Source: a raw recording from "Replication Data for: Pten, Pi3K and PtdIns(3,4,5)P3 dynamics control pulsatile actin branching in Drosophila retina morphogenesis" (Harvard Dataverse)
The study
The authors film the living Drosophila retina (pupal stage inferred, exact age not recorded) and compare wild-type eyes with eyes altered in Pten, Pi3K or Rac, using reporters of junctions, F-actin, myosin II and signalling molecules. Pi3K makes the membrane lipid PIP3; Pten removes it.

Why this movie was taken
It is one of several junction recordings of pten3 mutant eyes (EGUF method), collected alongside wild-type and Pi3K21B mutant movies for comparison. It is a single face-on confocal view. Grey is alpha-Catenin::Venus, marking adherens junctions and so cell outlines. As general background, each ommatidium has four cone cells inside two primary pigment cells, surrounded by lattice cells and bristles. There are 60 frames, 60.9 s apart, 0 to 59.9 min; 0.122 µm per pixel according to the caption. Time 0 is only the first frame shown; no stimulus is recorded. Stacks were z-aligned, smoothed, projected, drift-corrected and brightness-corrected, so depth is lost and intensity changes are unreliable. Black margins may be padding. The eye is curved and the slab thin, so a changing visible area or dark edges may reflect focus drift.

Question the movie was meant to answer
In a pten3 mutant eye, do cell contacts and cell shapes change over an hour, and if so, where and how?

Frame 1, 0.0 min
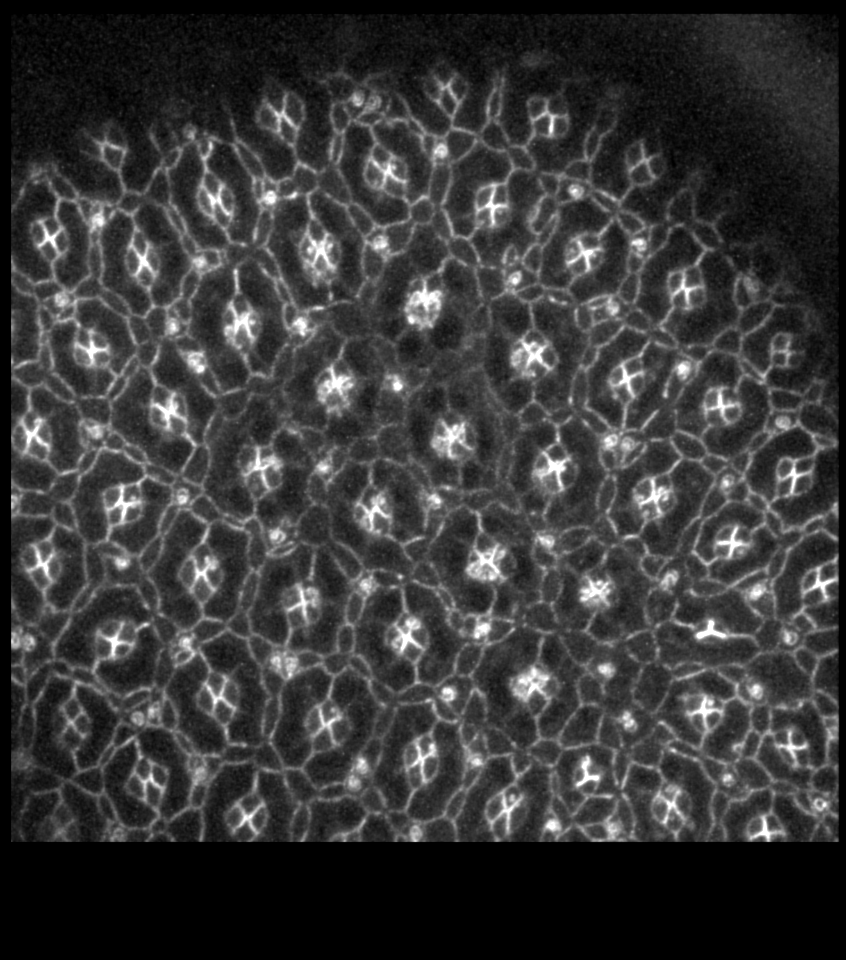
The pupal retina is an epithelium in which four cone cells sit inside two primary pigment cells, and lattice cells and bristle groups fill the space between neighbouring ommatidia. Adherens junctions, marked here by alpha-Catenin, couple these cells to their actomyosin. Contact lengths therefore reflect a balance between contraction, adhesion and the actin-driven protrusion that can re-expand an edge. In wild-type retinas, other work shows lattice edges repeatedly shortening and lengthening as the lattice is refined. PIP3 can recruit regulators of actin and Rac, so losing Pten, which should leave PIP3 high, might shift that balance. The movie asks whether contacts in this mutant still change, and where.

At the start, the tissue is already patterned and continuous: most cone quartets meet in a bright cross, enclosed by their primary cells. The lattice is uneven, with slender cells beside broad, rounded or polygonal ones, and in places more than one cell separates ommatidia. A few ommatidia have abnormal cores, including two with three-armed cone contacts, suggesting a missing cone cell. One frame cannot tell whether these irregularities come from the mutation or from unfinished patterning. Lattice outlines fade near the middle, probably because the thin slab misses their junctions on the curved eye, so this is not evidence of lost adhesion.

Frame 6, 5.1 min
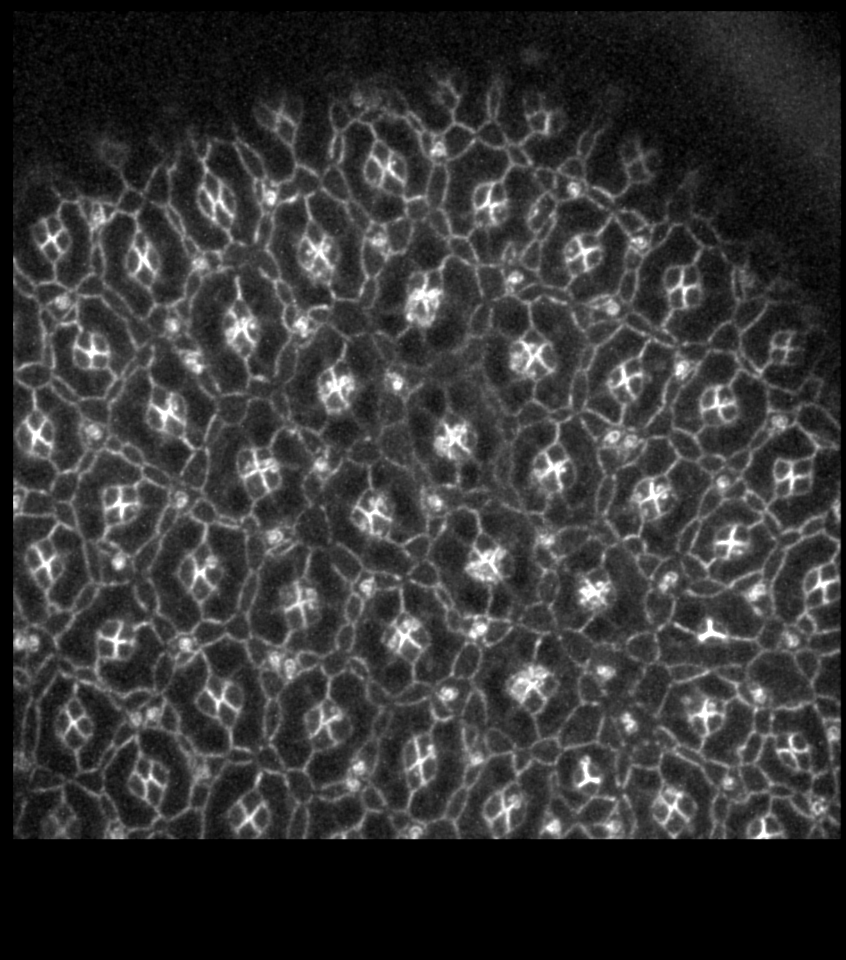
The retinal epithelium keeps its arrangement over these five minutes. The cone quartets hold their central contacts, both three-armed cores keep three arms, and the lattice cells that can be followed keep the same neighbours. Stable cone contacts fit the strong, cadherin-rich junctions known from other work, and a lattice this steady means that any contraction and re-expansion of its edges is so far small, slow or balanced. Slight bends and length changes do occur along some lattice edges, but none progresses clearly enough to call a pulse.

Near the centre, lattice junctions almost vanish by 2 min and are back in the same places a minute later, while ommatidia at the eye's rim fade. Junctions would hardly dissolve and rebuild identically that fast, so the slab has most likely moved in depth across the curved eye. This strengthens the earlier reading that the pale centre is not lost adhesion. Whether Pten loss alters edge dynamics remains open.

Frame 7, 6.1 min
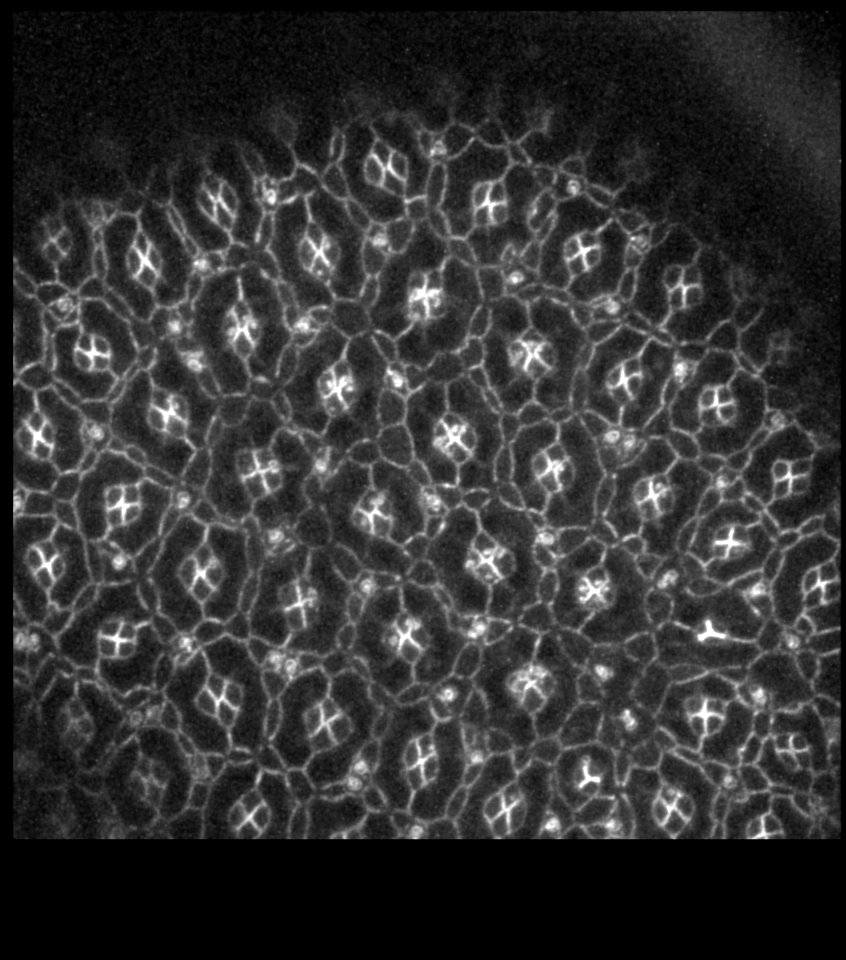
The central lattice is an intact epithelial sheet. Around the ommatidia whose borders were barely traceable a minute ago, primary cells and lattice cells now show continuous alpha-Catenin outlines, including several broad, polygonal lattice cells near a bristle group. Ommatidia at the eye's rim and in one corner fade at the same time, so the slab has again shifted across the curved eye rather than the cells having assembled junctions. This supports the earlier reading that adhesion was never lost there.

The central cone quartets stayed visible while the lattice around them was missing, so their strong contacts probably span more depth, or lie at a slightly different level, than the thin lattice junctions.

Where borders are clear at both times, lattice cells keep their neighbours, and both three-armed cores are unchanged. No edge shortens or grows convincingly over this minute. The newly visible central edges can be judged for pulsing only from here on.

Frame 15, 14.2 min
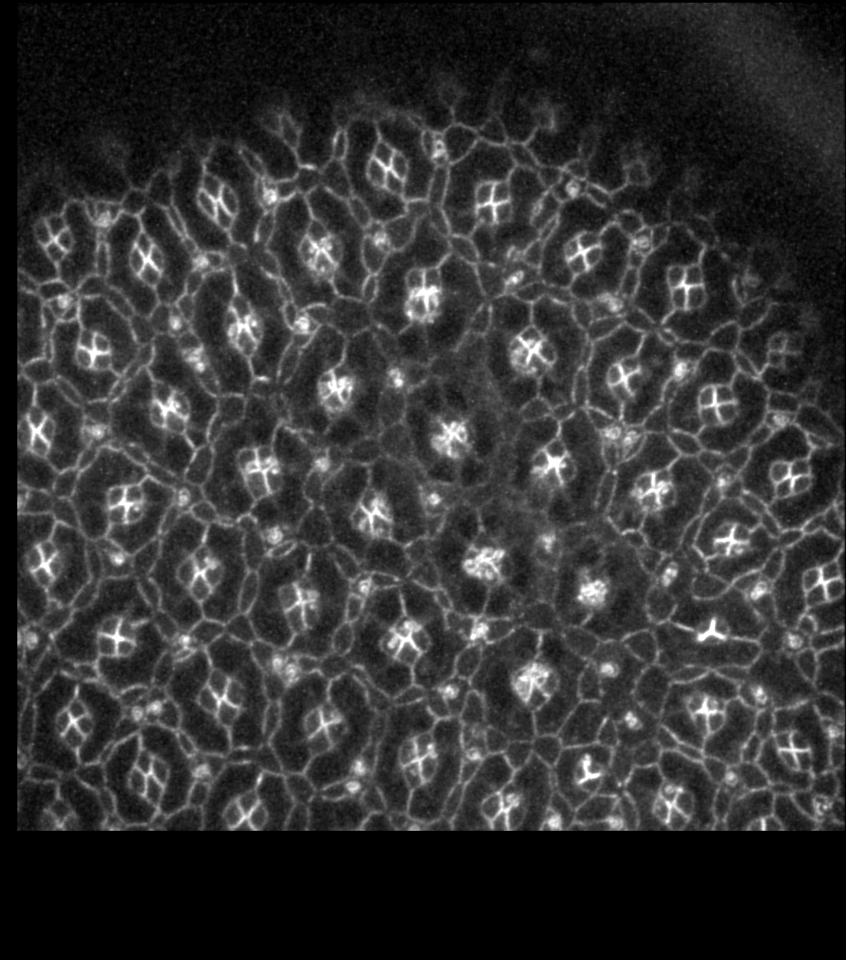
Most of the epithelium keeps its cell arrangement over these eight minutes, but individual lattice cells are giving up apical area. Beside a bristle group toward the left rim, one small lattice cell shrinks from about 3 to under 2 µm² by 10 min, and its outline can no longer be separated from its neighbours' from about 11 min. A slender cell above another bristle group narrows more slowly, from about 4 to 2.5 µm². Both sites stay in sharp focus, so depth alone is a poor explanation. Contraction of these cells' apical edges is the likeliest cause, though myosin is not imaged. Shrinkage could precede either re-expansion or loss of the cell.

The largest change in view is the layer sampled. From about 11 min the central lattice outlines fade, while ommatidia at the eye's rim and in one corner sharpen, as expected of a slab sinking into a domed eye. In the fading centre, cone crosses give way to lobed, rosette-like clusters of alpha-Catenin. These are probably photoreceptor junctions, which lie just beneath the cone cells. This qualifies my earlier explanation: some of the signal that persisted in those cores may come from photoreceptors rather than deep cone contacts.

Both abnormal cores remain three-armed. One looks slightly more symmetric, but that could reflect depth.

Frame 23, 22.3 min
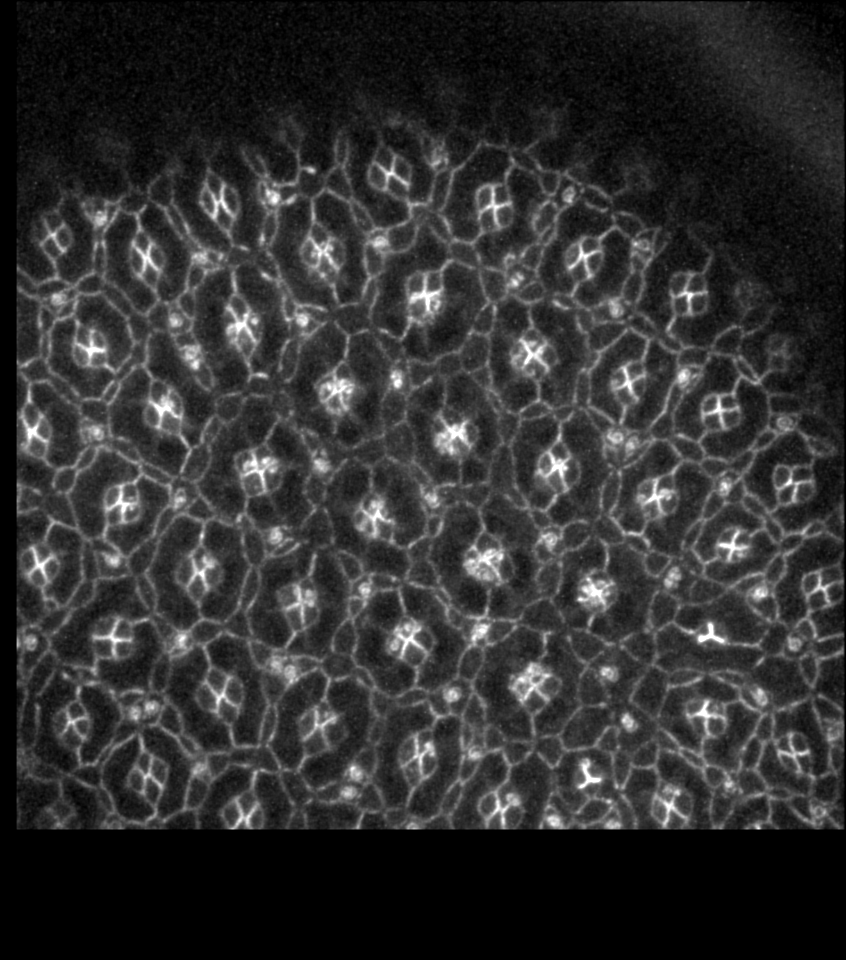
The lattice is now exchanging contacts locally while most of the retina holds its arrangement. Toward the left rim, where the small cell beside a bristle group had lost its outline, the next lattice cell lengthens into that place by about 22 min and reaches the bristle group. The slender cell above the other bristle group narrows from about 2.5 to under 2 µm² by 20 min, and its two long edges then blur together. Beside the lower three-armed core, the two parallel edges of a thin lattice cell between neighbouring ommatidia also converge and weaken from about 18 min. These places remain in focus. The likely process is loss of apical area followed by spreading of a neighbour; whether the shrinking cells leave the epithelium is not visible.

The central lattice is intact. Its outlines fade until about 18 min, leaving mainly rosettes and bristle-group spots, and by 19 min a continuous network is back while rim ommatidia dim. Slow loss followed by complete return within a minute fits the slab drifting deeper and then moving back up, rather than junctions dismantling and reassembling.

Several central cores now show cone-cell outlines together with lobed clusters inside them, which supports the photoreceptor reading. Both abnormal cores remain three-armed.

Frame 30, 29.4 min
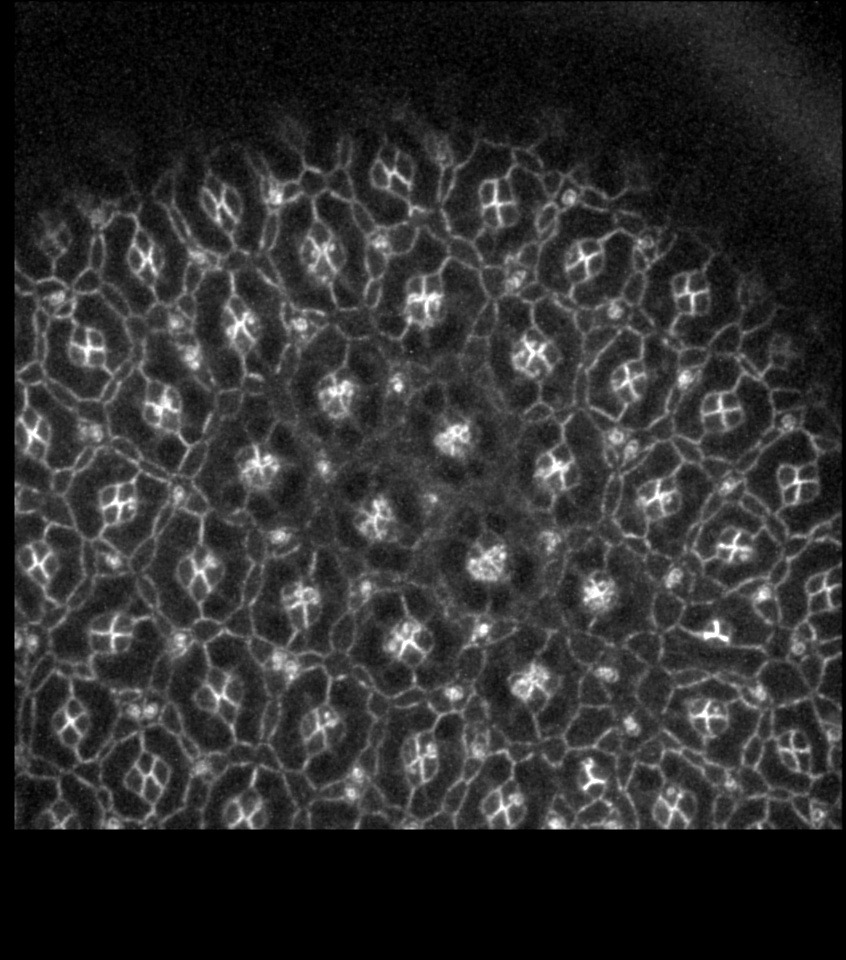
The lattice continues to remodel locally. Beside the lower three-armed core, the thin lattice cell shortens to a tiny oval by about 25 min and then loses its outline, leaving a gap in the junction signal between the primary cells of two ommatidia by about 28 min. The strand left by the slender cell above a bristle group also grows fuzzier, with no cell interior visible. Toward the left rim, the cell that spread to the bristle group is now a broad oval. The gap may mean that the shrunken cell's junctions have dropped out of the slab, or that the flanking cells meet through a contact with little alpha-Catenin. Neighbouring edges stay sharp, so a general depth change does not explain it.

At the centre, the sampled layer sinks below the junctions again. Outlines thin from about 24 min and are largely gone by 28–29 min, leaving rosettes, probably photoreceptor junctions, ringed by dark profiles that may be nuclei or cell bodies beneath the adherens belt.

The rim does not respond uniformly: one cone quartet at the lower-left edge sharpens while another at the upper-left rim dims, so the eye probably also tilts or slides. Normal quartets keep their crosses, and both abnormal cores remain three-armed.

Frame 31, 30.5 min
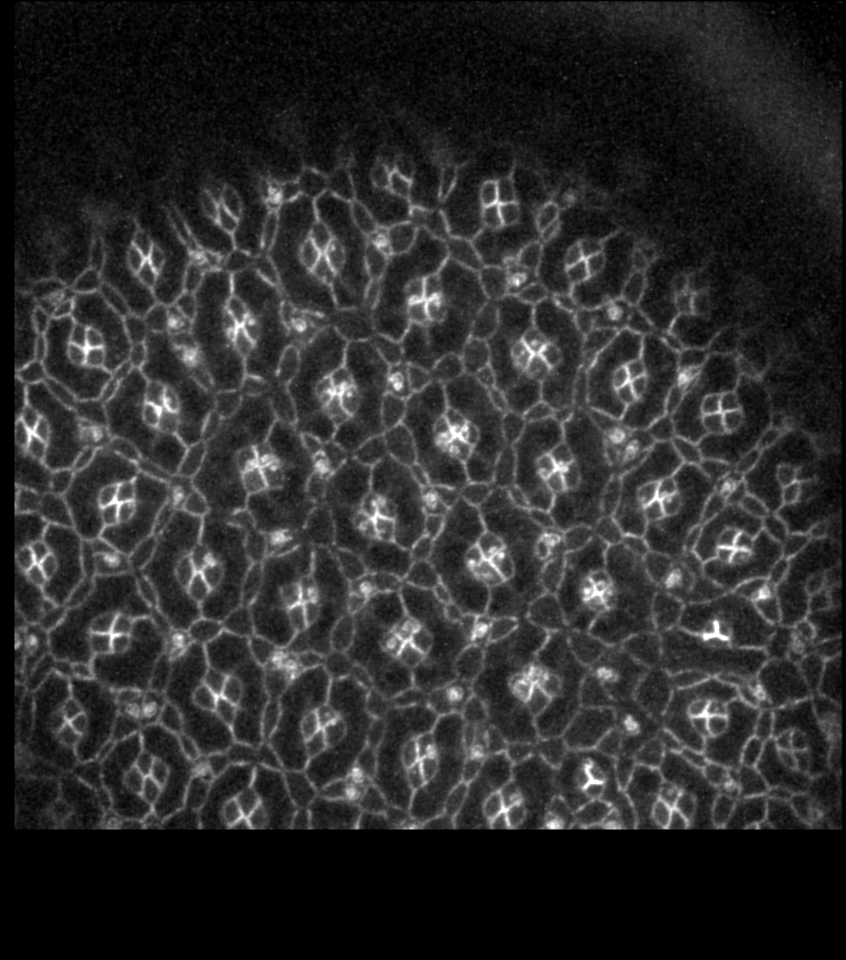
The central lattice cells and primary cells are still joined in a continuous sheet, and the slab has returned to the level of their adherens junctions. Within one minute, alpha-Catenin outlines reappear around every central ommatidium, including the primary–primary contacts running from cone cells to lattice, while ommatidia around much of the rim dim or disappear. This slow loss and abrupt return fits a shift in sampled depth far better than cells rebuilding an entire network at once.

The same shift tests the local changes. The gap beside the lower three-armed core does not refill, and the slender cell above the bristle group still shows no interior. Those contacts have therefore probably changed, rather than merely slipped below the slab with the centre. One returning lattice cell, next to a central ommatidium, is also much broader: about 17–20 µm², against about 5 µm² when last sharply outlined near 10 min. It has probably spread its apical surface.

The dark rounded profiles around the central cores give way to junction-bounded primary cells, which supports reading them as nuclei or cell bodies beneath the junctions. Cone crosses reappear over the lobed clusters. Both abnormal cores stay three-armed, and no edge clearly changes length within this minute.

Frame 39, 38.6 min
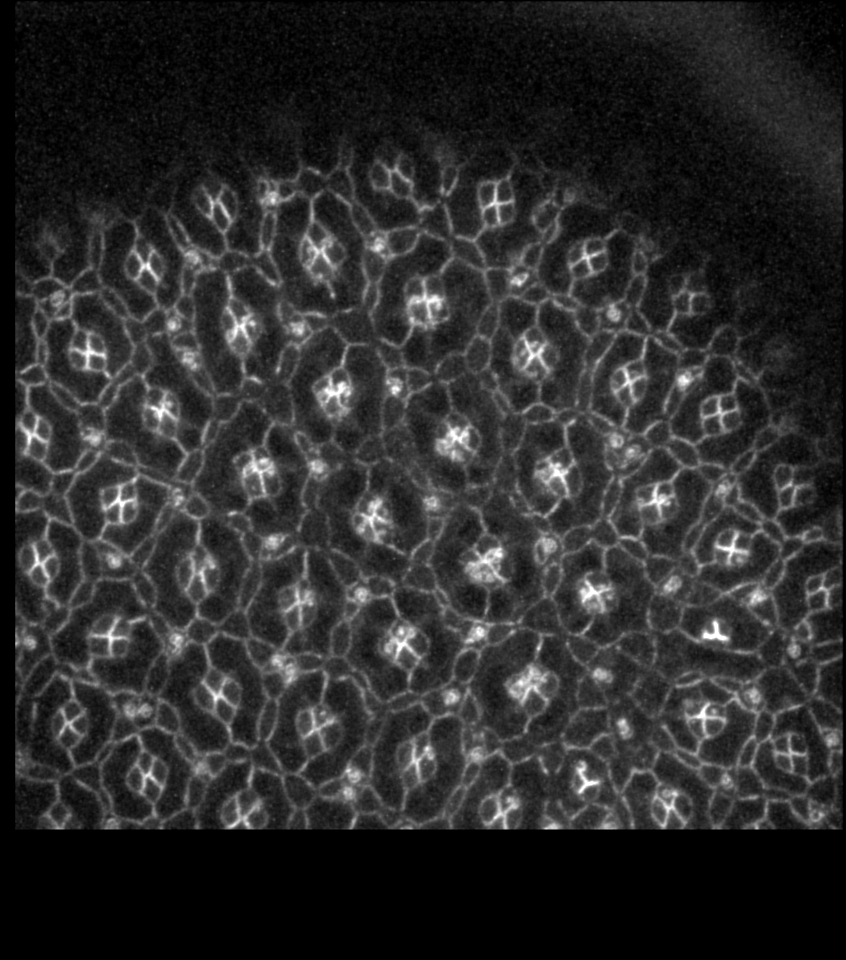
Lattice cells change their apical shape over these eight minutes while most central neighbours stay the same. Beside the lower three-armed core, the junction gap persists to about 36 min; then the lattice cell above it opens downward into a wedge, and by 38.6 min a new pair of edges stands about 1.5 µm apart where the thin cell had been. Above the bristle group, the strand left by the slender cell disappears, and the lattice cell below it begins to face the gap. A different lattice cell, toward the left rim, enlarges from about 5 to 7 µm². Together these changes suggest neighbours re-expanding as contracted edges give way, probably through protrusion or relaxed tension, neither of which is imaged.

The central lattice can now be followed almost continuously from 30.5 to about 35 min, and there primary cells, lattice cells and bristle groups keep their contacts. By 38.6 min some central outlines are fainter and rosettes stand out more, so the slab is probably sinking again, more gently than before.

Normal cone quartets keep their crosses, and both abnormal cores still have three arms. The lower core's arms change angle slightly. The upper core now sits slightly off the line of its primary–primary contacts, a small shift that persists across the depth change.

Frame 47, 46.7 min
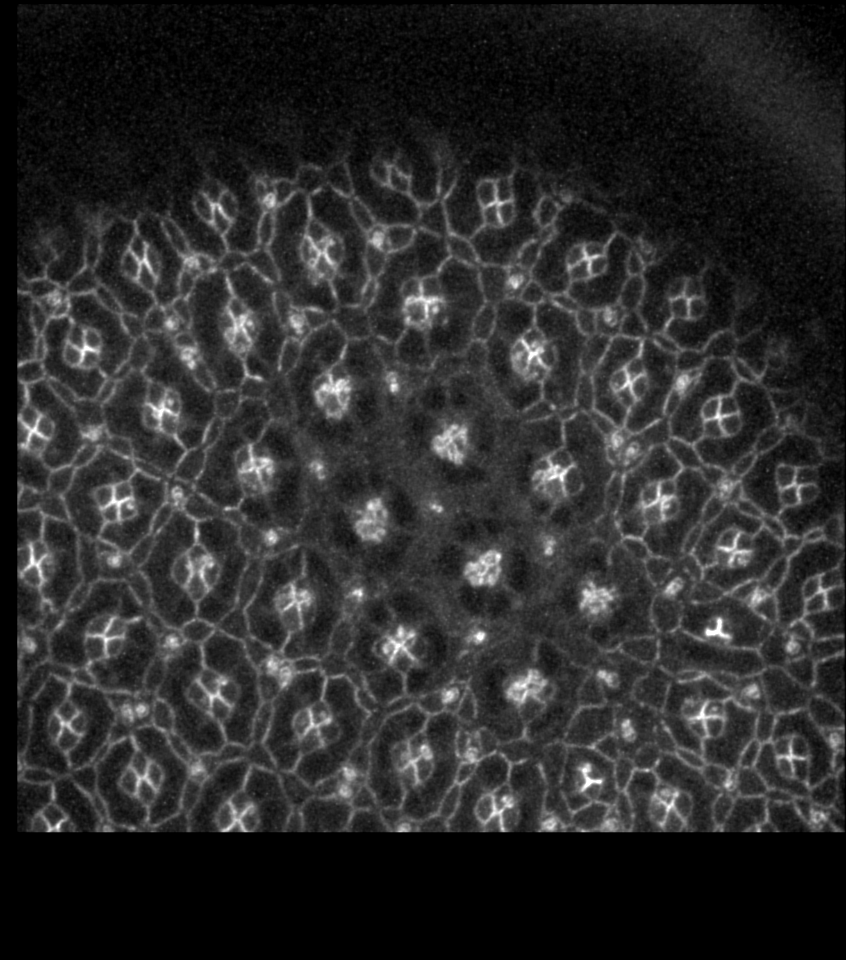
The lattice re-expands into the place where a contact had collapsed. Beside the lower three-armed core, the lattice cell above the gap and the one below it lengthen toward each other and meet by about 45–47 min, with their flanking edges now about 2.2 µm apart. The thin cell that first separated these ommatidia cannot be recognised. Above the bristle group, the lower lattice cell likewise lengthens from about 4 to nearly 7 µm² into the gap left by the slender cell. Both look like local contraction followed by neighbour expansion, and at least the first replaces one lattice contact with another. The enlarging lattice cell toward the left rim reaches about 8 µm².

The sampled layer meanwhile passes below the adherens belt at the centre. Outlines fade first around the upper central ommatidia at about 41 to 43 min, then around their lower neighbours by 46.7 min, as right-hand rim quartets sharpen. An outward-spreading loss fits a slab sinking through a dome better than cells releasing adhesion. Thin lattice and primary-cell outlines mostly go before the cores change, which supports cone contacts extending deeper than lattice junctions, with photoreceptor junctions beneath.

Both abnormal cores keep three arms; the lower one now looks a more even Y, possibly a small contact adjustment or a depth effect.

